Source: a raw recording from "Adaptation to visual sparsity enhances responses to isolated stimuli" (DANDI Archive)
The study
The authors use two-photon calcium imaging of genetically targeted motion-vision neurons in living, head-fixed Drosophila viewing light and dark patterns, to ask how ON (brightening) and OFF (darkening) pathway cells adapt to stimulus sparsity, that is, whether contrast changes are rare and isolated or dense.

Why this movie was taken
It is one of many recordings across cell types and flies, not chosen for its content, so it may be uneventful. Tm2 neurons (OFF-pathway medulla cells) express GCaMP6f (brighter = more calcium; genotype w/+; R28D05AD, UAS-GC6f; R82F12DBD/+) in a female 2-7 days old. One optic lobe plane, 930 nm excitation. Top: fluorescence. Bottom: difference from each pixel's clip median (grey none, white brighter, black dimmer). First minute of 15; 195 frames, each averaging 4 raw frames, about 0.31 s apart at the stated 13 frames/s (the file also carries a conflicting rate of 3). Stimuli and their times are not recorded; no scale; orientation may be rotated or mirrored. Background subtracted and smoothed; bleaching not corrected. Speckle is photon noise; paired black and white edges may be tissue motion, faint stripes stray stimulus light.

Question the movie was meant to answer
Does calcium in Tm2 neurons change during visual stimulation, and if so where, when and in which direction?

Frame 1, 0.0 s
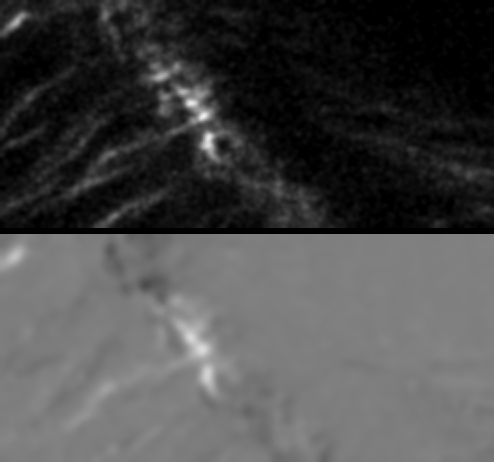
Tm2 neurons relay darkening signals through the fly's motion pathway, with roughly one cell for each point in visual space. From other work, photoreceptors inhibit the lamina cell L2 through histamine, so darkening releases L2, which excites Tm2 with acetylcholine. Tm2 depolarizes briefly and passes the signal from its lobula terminals to T5, the first direction-selective OFF cells. GCaMP6f reports the calcium entering during that depolarization, though it smooths fast events. The experiment asks whether these responses change when contrast steps are rare or dense.

Here Tm2 processes form a diagonal band of knotted varicosities, with thin, roughly parallel neurites running into it from one side. This is probably a layer of axon terminals in the lobula fed by individual axons, although a medulla layer remains possible. The faint fibres on the far side may be other Tm2 neurites.

Calcium is already uneven. The central stretch of the band, about 60% above its clip median, and a neurite joining it are raised, as is a separate fibre segment at the edge, while neighbouring stretches of the band are about 20 to 45% below. Because Tm2 is retinotopic, this could mean a few columns are active, but a small tissue shift, early unbleached signal or response to scan onset could contribute.

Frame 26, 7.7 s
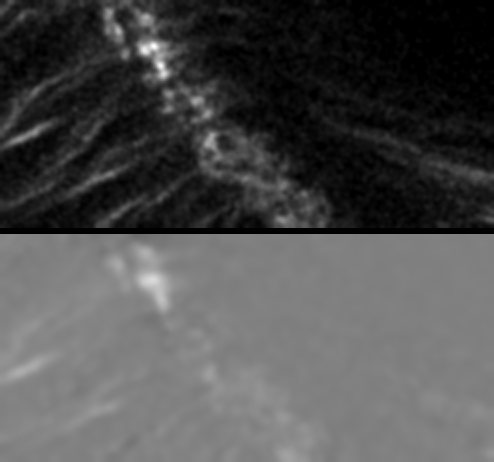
Tm2 neurons now gain and lose calcium together, with local differences on top. The terminals and neurites drift to about 30% above median by 3 s, drop to about 40 to 50% below it at 4.9 s, recover to 30 to 50% above by 5.8 s, fall again at 6.8 to 7.1 s and are back by 7.7 s; the far-side fibres follow weakly. A visual field brightening and darkening about every 2 s could do this: photoreceptor histamine would hyperpolarize L2 in the light and withdraw excitation from Tm2, whose calcium in other work falls to bright bars (PMC8371135). L3 neurons, another photoreceptor target, show falls at 4.9 and 7.1 s in another fly's first minute, so a shared stimulus is likely.

Groups also differ, as expected if each column sees its own point in space. The central terminals active at the start fall back near median by 1.2 s and brighten again, more weakly, at 6.5 s together with the same neurite, which is probably their parent axon. That recurrence makes scan onset or early unbleached signal a poor explanation for the first rise. Terminals at one end of the band, below median at the start, swing most: about 60% above at 5.5 to 6.2 s, below at 6.8 s, and 70% above by 7.7 s. The varicosities largely keep their positions, so tissue motion is unlikely to explain these gains.

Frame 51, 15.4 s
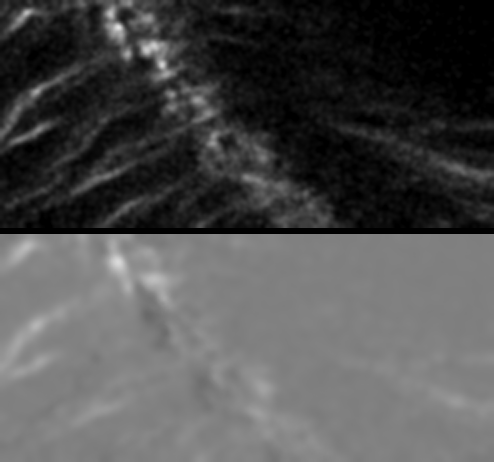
Tm2 neurons keep up a shared calcium rhythm of about 2 s, with local differences riding on it. Calcium signal falls across almost the whole band and its neurites at 8.9, 11.1, 12.9 and 15.1 s, and recovers by 9.8, 11.7, 13.8 and 15.4 s. Terminals drop by about 30 to 40% and neurites by up to half. A field alternating between light and dark every second or so could do this: photoreceptor histamine would hyperpolarize L2, withdraw excitation from Tm2 and reduce calcium entry; darkening would restore it. L3 neurons in another fly fall at the same times, within one sample, in the same first minute, which strongly favors a shared stimulus. The varicosities also dim in place without blurring, and the far-side fibres fall by about a fifth or less, so focus movement or a change in excitation is a poor explanation.

Recovery is uneven. Terminals at one end of the band rise most, to about twice their median at 8.0 and 9.8 s and 50 to 60% above it at 11.7 and 14.2 s, with a weaker group farther along; by 15.4 s a neighbouring row at that end and two neurites are stronger. Paired dark and bright edges suggest some tissue shift then. Most columns therefore follow one rhythm, but those at this end respond more strongly, perhaps because the field changes more at their points in space.

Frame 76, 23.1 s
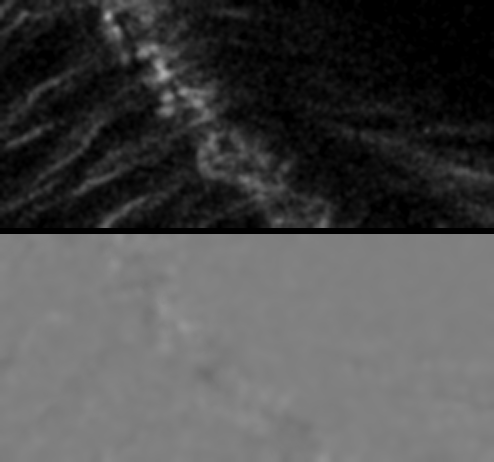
Tm2 neurons go through one more shared loss of calcium signal, then the rhythm stops. At 16.6 to 16.9 s the terminals lose about 40%, the neurites about half and the far-side fibres about 20 to 30%, and by 17.5 s they have recovered. This is the seventh fall since 4.9 s, at a steady spacing of about 2 s, as alternating full-field light and dark would impose. To fall this far, the neurons must hold some calcium between falls, probably through tonic L2 excitation that brightening removes.

The next fall, due near 19 s, does not come, nor does any later one in this interval. L3 neurons in another fly stop the same rhythm after 17.2 s, so the alternating stimulus probably ended rather than Tm2 adapting to it. The unequal falls of neurites and far-side fibres also argue against a simple change in excitation.

Afterward, terminals in the upstream half of the band stay raised, with one group about 80% above median at 18.2 s and 60% above at 19.7 to 20.0 s, partly overlapping slight tissue shift. By 23.1 s the population is near its median, with no strong local response.

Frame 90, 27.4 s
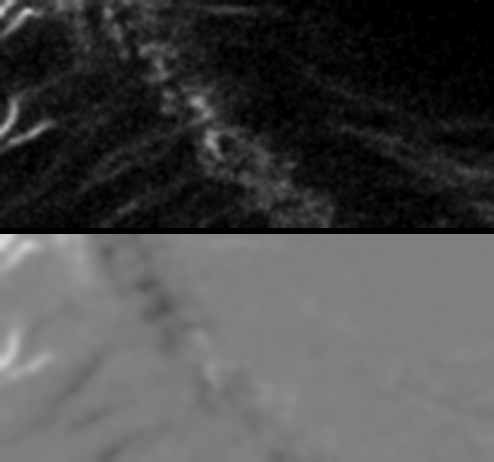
A few Tm2 neurites now stand out sharply after much of the population has gone quieter. From about 24.6 s calcium sinks gradually: by 25.5 to 26.2 s the neurites are about 30 to 35% below median, the band as a whole and the far-side fibres about 15 to 20%, and the far end of the band as much as half at 25.8 s. This slow decline differs from the abrupt falls of the earlier rhythm. A bright region spreading over these columns would fit, because Tm2 calcium falls to bright bars in other work (PMC8371135).

Between 27.1 and 27.4 s, several neurite segments at the edge brighten steeply and a faint strand appears beside one end of the band, while terminals at that end and the other neurites stay low or dim further. Local darkening could depolarize those axons and let calcium in; antagonistic surrounds, also known for Tm2, could suppress their neighbours. However, one bright segment curves where no such fibre was clear before, and the strand is also new, so tissue moving in depth may have brought other Tm2 processes into the plane.

Before the decline, activity was weak and local: central terminals rose modestly at 23.7 s, and some beyond the ring-shaped group by about 30% at 24.3 s. None of the earlier 2 s falls returned.

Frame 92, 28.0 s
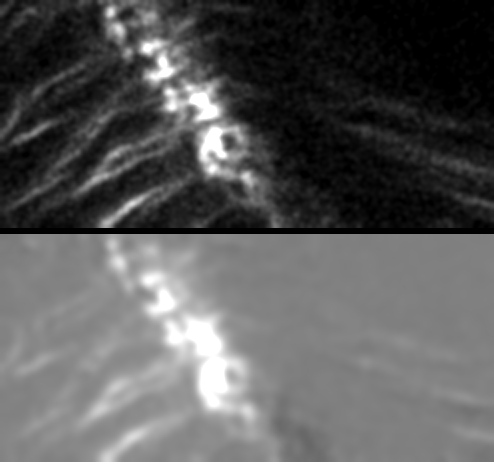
Tm2 neurons are now activated in sequence, column after column, in the clearest candidate visual response so far. Calcium first rose in neurites at the edge; by 27.7 s it surges in the terminals at the nearest end of the band, and by 28.0 s the central terminals peak while the first ones fade. Their neurites brighten in the same order, as does a far-side fibre at 27.7 s. In a retinotopic population, this suggests a dark edge or bar sweeping across the visual field, depolarizing each column through L2.

A dip runs ahead of the peak: the end terminals dim just before firing, then the central ones, and now the terminals beyond them. Antagonistic surrounds could cause this, as could a bright region preceding the dark one. Recognizable terminals, including a ring-shaped group, brighten in place, so tissue motion cannot explain the sweep. My caution at 27.4 s now looks excessive: those edge neurites, with the curved one still faintly visible, were probably the first to respond.

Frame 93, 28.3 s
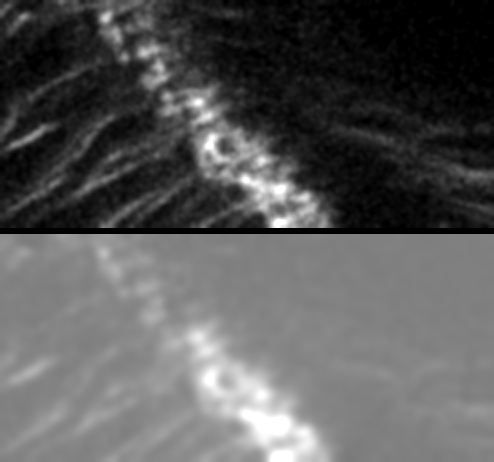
Tm2 activation has now reached the far end of the band, completing a sweep across the terminals in view. The far terminals, nearly dark and below median at 28.0 s, now carry the strongest calcium signal and clearly exceed their median, so this is more than recovery from the dip. Central terminals, including the ring-shaped group, have lost much of their peak, and those at the first end are only slightly raised. As the peak took about 0.6 s to move from one end to the other, this fits a dark edge or bar crossing neighbouring columns, each depolarized through L2.

The fast fall behind the peak suggests that calcium entry is brief and soon outpaced by clearance; returning light may also withdraw L2 excitation. The dip-then-rise order holds again, but still cannot separate surround inhibition from a leading bright region. The ring and far-side fibres shift slightly, too little to explain a transfer of calcium along the band.

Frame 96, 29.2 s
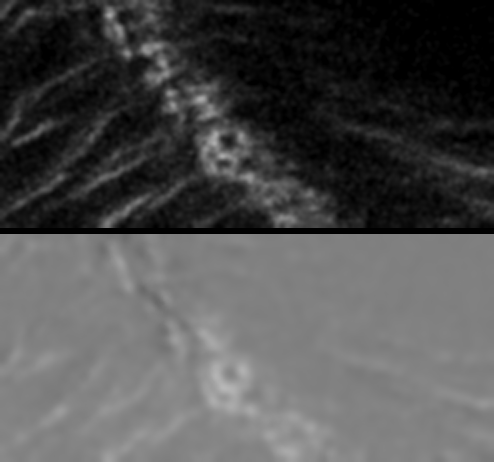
Tm2 neurons are shutting down after the sweep, and calcium in the terminals falls steeply within about a second. The far terminals, strongest at 28.3 s, lose much of their signal by 28.6 s. By 29.2 s they and the ring with its neighbours are still roughly half above median, while the first end is already back to it. Calcium entry has probably stopped as L2 excitation faded, leaving pumps and exchangers to clear the rest; GCaMP6f's own decay limits how fast that can appear.

The decline does not simply follow the order of activation. Terminals just upstream of the ring hold or slightly regain their calcium signal at 28.6 s, while neurites leading toward them brighten, and then both fade. A second, weaker dark feature could have re-excited those columns, so my picture of calcium falling steadily behind a single passing edge was too simple.

Paired edges in the upstream band and a second gap appearing beside the ring suggest slight tissue movement. This could affect these small differences, but not the large shared fall.

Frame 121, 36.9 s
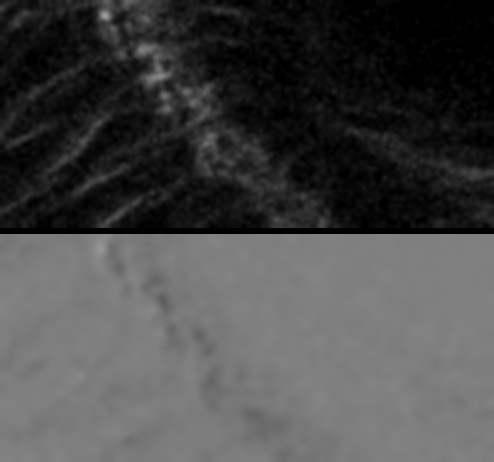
Tm2 neurons dip where the sweep began, then go through a second, weaker activation and drop to low calcium. Most terminals settle toward median by 30.5 to 31.7 s, but one group near the first end sinks to about 45% below it at 30.8 to 31.1 s, some 3 s after firing. Returning light or late inhibition could cause this, although paired edges show some tissue shift around then.

From 32.0 s the upstream half and the ring rise. One side of the ring peaks first, at about 60% above median at 32.6 s, first-end terminals reach a similar level at 33.5 s, and one side of the ring is again strongest by 34.5 s. Darkening probably drove L2 again. This order does not repeat the sweep, so separate local events are likelier than a slower edge crossing the same columns.

The ring had brightened all round by 29.2 s, whereas now mainly one side responds, so it probably contains terminals from several Tm2 cells surrounding unlabelled tissue.

Calcium nears median at 35.7 s, and by 36.9 s the band and its neurites are about a quarter below it, roughly half the depth of the earlier shared falls. Weaker L2 drive could lower calcium throughout the cells, but the ring also blurs, so a small focus shift may contribute.

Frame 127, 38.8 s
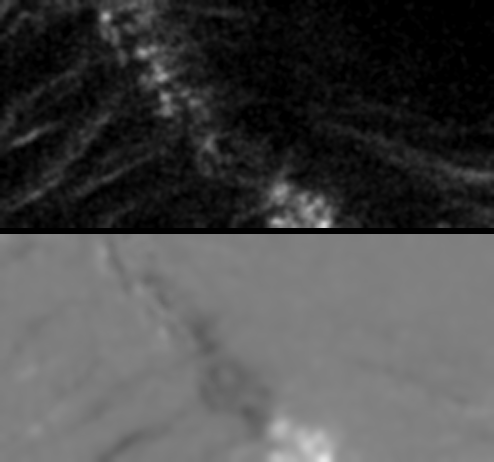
Tm2 neurons at the far end of the band switch abruptly from low calcium to strong activation, while their neighbours are suppressed. Weaker local activity comes first: terminals just upstream of the ring, with one side of the ring, rise at 37.2 s, then those near the first end at 37.5 s as the first group fades. Calcium then falls through most of the band and its neurites by 38.5 s, deepest in the far half. By 38.8 s the far terminals surge within one sample, probably because darkening drove L2 in those columns.

The ring and central terminals stay low, and a neurite running toward the ring dims too, so it may be their parent axon. Unlike the sweep at 28 s, no strong wave crossed these columns before the far end fired. A dark feature could be entering from the opposite side, or this could be local darkening with surround inhibition next to it. The far terminals' gain is too large and local for the slight tissue shift to explain.

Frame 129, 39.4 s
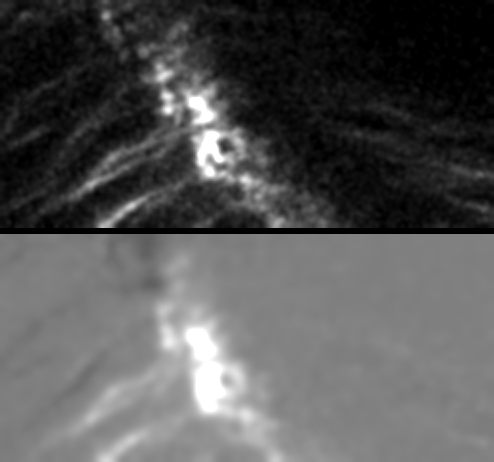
Tm2 neurons are now firing in the reverse order from the 28 s sweep, as expected if a dark edge or bar crosses their columns in the opposite direction. Calcium spreads from the far terminals to those beside the ring by 39.1 s. By 39.4 s it peaks in the ring and the terminals just upstream, while the far end falls back. This makes purely local darkening, my alternative at 38.8 s, unlikely. The same columns respond strongly either way, consistent with other work in which Tm2 is not direction-selective and T5 computes direction from the timing of its inputs.

The dip again leads the peak: upstream terminals dim at 39.1 s before firing, and the first end is below median at 39.4 s. It therefore travels with the response, but surround inhibition and a leading bright region both remain possible. The first end briefly rose at 39.1 s, hinting at a second dark feature.

The neurite that dimmed earlier brightens with the ring, supporting it as a parent axon.

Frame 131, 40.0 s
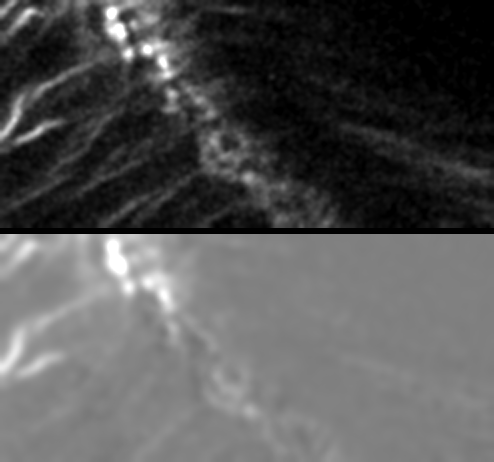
The reverse sweep reaches the first end of the Tm2 band and runs on into the edge neurites, so these columns fire in mirror order to the 28 s sweep. The first-end terminals, below median at 39.4 s, surge by 39.7 s as the ring falls. By 40.0 s the strongest calcium lies in the outermost terminals and edge neurites, including the curved one. Neurites also take turns, from those near the ring to the edge, so the axons probably keep the retinotopic order.

The curved neurite and a faint strand beside the band reappear exactly when the sweep arrives, so the depth movement I suspected at 27.4 s is less likely than calcium revealing dim processes. The crossing takes roughly 0.9 s, one sample longer than before, so its speed may be similar.

The ring ends slightly above median, with no clear dip behind the peak. A symmetric surround should suppress both sides, but lingering calcium or slow GCaMP6f decay could mask a trailing dip.

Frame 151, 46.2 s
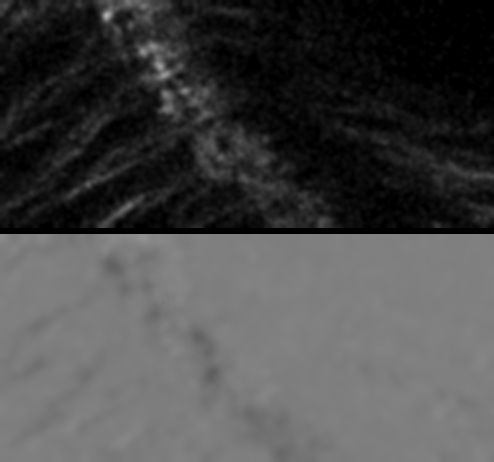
Tm2 neurons clear the calcium from the reverse sweep within about a second, then show only weak, mostly local activity. By 40.9 s the first-end terminals have fallen from their peak to about median, and parts of the upstream band sit slightly below it, while the outermost edge neurites are still raised. This is a possible shallow trailing dip, which slow GCaMP6f decay could have hidden at 40.0 s; surround inhibition or returning light could cause it. Terminals just beyond the ring, which fired early, still hold about half above median at 40.3 s and fade by 41.2 s, perhaps re-excited by a second, weaker dark feature.

After near-median calcium at 42.2 s, first-end and upstream terminals rise modestly, most from 44.0 to 44.6 s, and weaken by 45.2 s, with no strong wave toward the far end. Small local darkening could drive this, but paired edges suggest tissue shift contributes.

At 46.2 s, the far half of the band falls to about a third below median and the neurites to about a quarter below, while the first end stays close to median. Weaker L2 drive would fit. The ring has blurred again, as at 36.9 s, so a small focus change may contribute, although it would have to affect one half more than the other.

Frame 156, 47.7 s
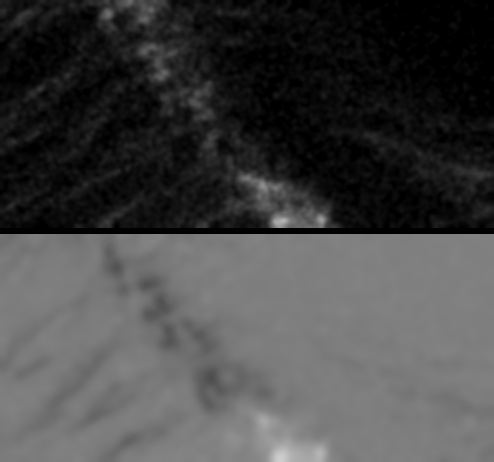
Tm2 neurons at the far end of the band switch from low calcium to strong activation again, about 9 s after the similar onset at 38.8 s. A small rise in the ring and the terminals just upstream comes first, at 46.5 s, and soon fades. Calcium in the far half stays low and falls further by 47.4 s; then, by 47.7 s, those terminals surge up to the edge of the ring, probably because darkening drove L2 in their columns. The same onset suggests another dark edge or bar entering from that side, but no spread along the band is visible yet.

The ring, the upstream terminals and most neurites dim in the same sample. This loss reaches the first end, many columns ahead of the response, so a broad leading bright region fits more easily than a narrow surround, though wide-field inhibition or focus change could contribute. Since the ring sharpened at 46.5 s while the far half stayed dim, blur alone poorly explains the low calcium there.

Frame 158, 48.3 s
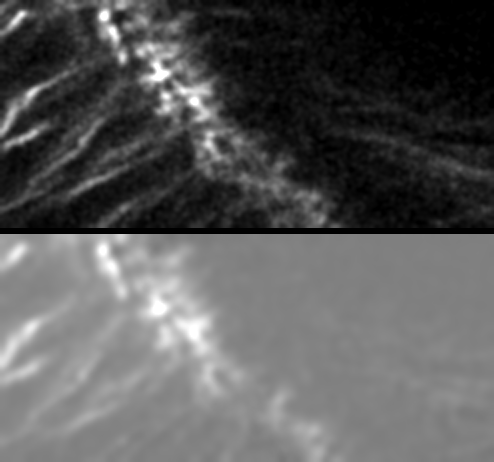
Tm2 neurons repeat the reverse sweep, confirming that the far-end onset at 47.7 s was the start of a wave, as a dark edge or bar crossing their columns would produce. By 48.0 s calcium surges in the ring and the terminals on either side while the far end fades. By 48.3 s the strongest signal is in the upstream half, the first end and the edge neurites, including the curved one. Neurites near the ring peak first and the edge ones last, so the axons again follow their terminals.

The crossing takes about 0.6 s, one sample less than at 38.8 s, too small a difference to prove a faster stimulus. The first end stays below median until 48.0 s and then fires, whereas the ring and far end remain partly raised behind the wave. This leading-only dip favors a bright region ahead of the dark one, although lingering GCaMP6f signal could hide trailing surround inhibition. One side of the ring outlasts the other, again suggesting terminals from several cells.

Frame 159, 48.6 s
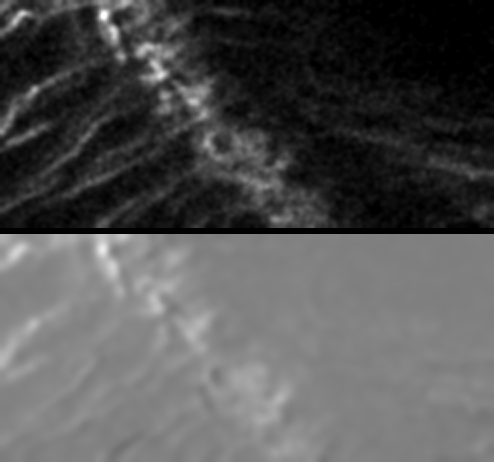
Tm2 neurons are clearing calcium after the second reverse sweep, roughly in the order they fired. The terminals just upstream of the ring lose much of their signal by 48.6 s, while the first end and edge neurites, activated last, fade less and remain the most raised. The dark edge has probably left most of these columns, so L2 excitation and calcium entry are falling while clearance continues.

Terminals just beyond the ring instead rise modestly, from about 30% to 55% above median, although the wave passed them earlier. They also held a late signal after the first reverse sweep, about half above median at 40.3 s, so a weaker second dark feature may trail the main one. However, the ring's opening has become rounder and darker, and paired edges mark its rim and some neurites; a small tissue or focus shift could therefore contribute.

No broad dip appears behind the wave, which still favors a leading bright region, but residual calcium and slow GCaMP6f decay could hide trailing inhibition.

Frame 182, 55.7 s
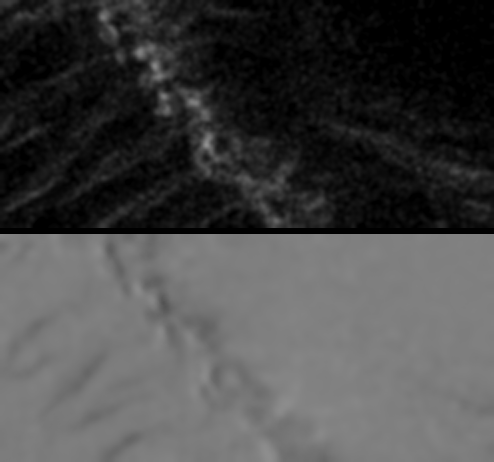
Tm2 neurons just beyond the ring fire a second time after the reverse sweep, then the population passes through weak local activity into another fall. Those terminals climb to about 85% above median at 48.9 to 49.2 s, and a group near the first end reaches about 40% at 49.2 s; both fade within the next second. A weaker dark feature trailing the main one probably re-excited these columns, since the signal regrows after the wave had passed.

The ring and its neighbours rise by about a third at 50.2 s. Far-end terminals do so at 52.3 s, one side of the ring at 53.2 s, and terminals nearer the first end weakly at 54.5 s. This order resembles a slow, weak reverse sweep, perhaps driven by a low-contrast dark feature, but separate local events fit equally well.

From about 53 s the far half sinks, to almost 60% below median at 55.4 s, while first-end terminals rise briefly. By 55.7 s the first half has dropped too and the neurites are about 40% below, while the far half partly recovers. A bright region withdrawing L2 excitation would fit, as before the earlier waves; paired edges show that tissue shift adds local differences. No broad wave is seen. If the roughly 9 s spacing of the reverse sweeps holds, another is due near 56.6 s; two sweeps are thin evidence for a regular stimulus.

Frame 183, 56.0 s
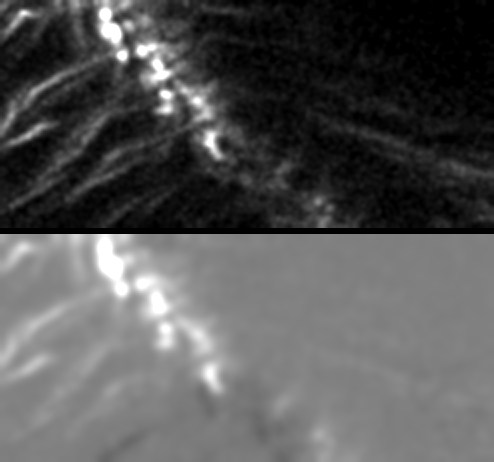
Tm2 neurons in the first-end half of the band switch from low calcium to strong activation within one sample, probably because darkening drove L2 in those columns. The first-end terminals rise most, with progressively weaker gains toward the near side of the ring, and edge neurites brighten with them. This gradient suggests a dark edge or bar entering as it did at 28 s. However, half the band rises together, so darkening across many columns at once is also possible until the far terminals fire in turn.

The reverse sweep I expected near 56.6 s is not what arrived: activation came slightly early and on the opposite side.

The rest of the ring, terminals just beyond it and a neurite leading that way remain below median, consistent with the leading dip. That dip did not begin with the drop at 55.7 s: the far half had been low for about 2 s and was deepest at 55.4 s, whereas the first end dipped only just before firing. A broad bright region ahead of the dark one fits this better than a narrow surround. Outermost far terminals rise slightly, perhaps from a separate weak feature.

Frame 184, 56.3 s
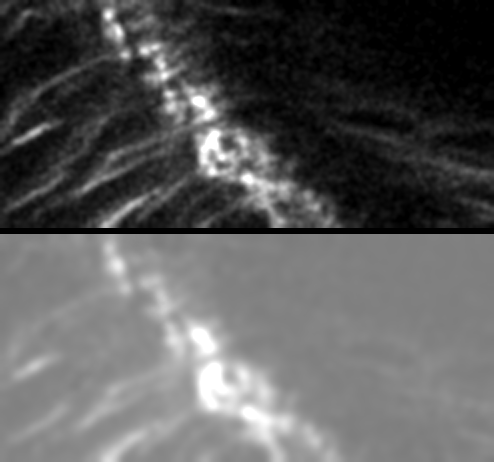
Tm2 neurons are now firing onward toward the far end, so the onset at 56.0 s was the start of a sweep in the same direction as at 28 s. The ring and the terminals just beyond it, below median one sample ago, now carry the strongest calcium, with a weaker rise at the far end, while the first end loses much of its peak. This handover makes simultaneous darkening of half the columns unlikely and fits a dark edge or bar exciting each column in turn through L2.

The ring's near side fired first and the rest followed, revealing a mesh with several openings, which supports terminals from more than one Tm2 cell. The neurite that was below median now brightens along its length, as does a strand joining the far terminals; these are probably axons of the newly active columns. Most edge neurites fade, though one segment stays raised.

No dip is visible behind the wave, although residual calcium could hide one.

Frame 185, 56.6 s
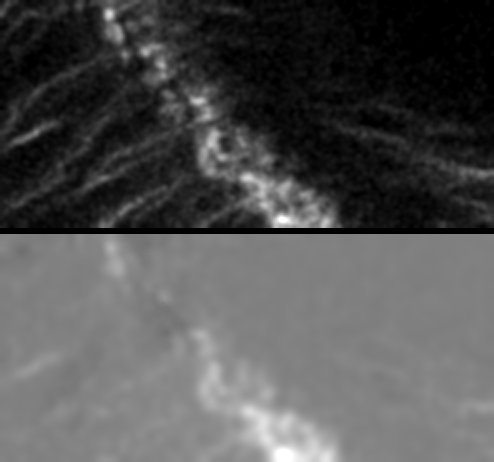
Tm2 activation reaches the far end of the band, completing a sweep in the same direction as at 28 s. The far terminals, only weakly raised at 56.3 s, now carry the strongest calcium, as expected if a dark edge or bar has reached their columns and excited them through L2. The ring has lost much of its peak but stays above median. The peak again crosses in about 0.6 s, so the stimulus speed was probably similar.

The neurites leading toward the ring are already close to median. Thin axons may clear calcium faster, having more membrane per volume, or may simply have admitted less.

Terminals between the first end and the ring drop to median or slightly below, hinting at a shallow trailing dip from surround inhibition or returning light. It is small and patchy, and slight tissue shift could produce it. The outermost first-end terminals remain mildly raised, so recovery does not strictly follow activation order.

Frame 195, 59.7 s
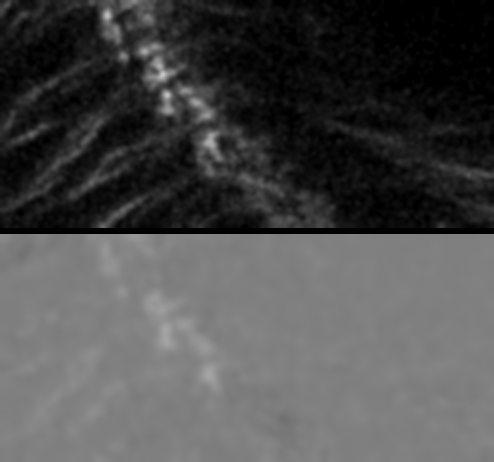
Tm2 neurons clear the calcium of the fourth strong wave quickly, then show a weaker, slower activation in the upstream half of the band. The far terminals lose most of their signal by 57.2 s and are near median by 57.5 s, as expected once L2 excitation ends, though they rise again by about 40% at 57.8 s, perhaps from a weak trailing feature. Terminals between the first end and the ring then sit up to about 30% below median, most clearly at 57.8 s, nearly 2 s after firing. That supports the trailing dip suspected at 56.6 s, though it is late for simple surround inhibition, and paired edges around 57.5 s show some tissue shift; a bright feature could also cause it.

By 59.1 s the ring's near side brightens, and by 59.7 s so do the upstream terminals and faintly some neurites, while terminals beyond the ring dim slightly. Similar weak upstream activity followed earlier sweeps by several seconds, so low-contrast or local darkening is plausible.

Over this minute, calcium rose in strong sweeps in both directions. L3 neurons in another fly, over the same first minute, show waves near 27, 40, 47 and 57.5 s with the same sequence of directions, so a shared visual stimulus is strongly supported, although its content was not recorded.

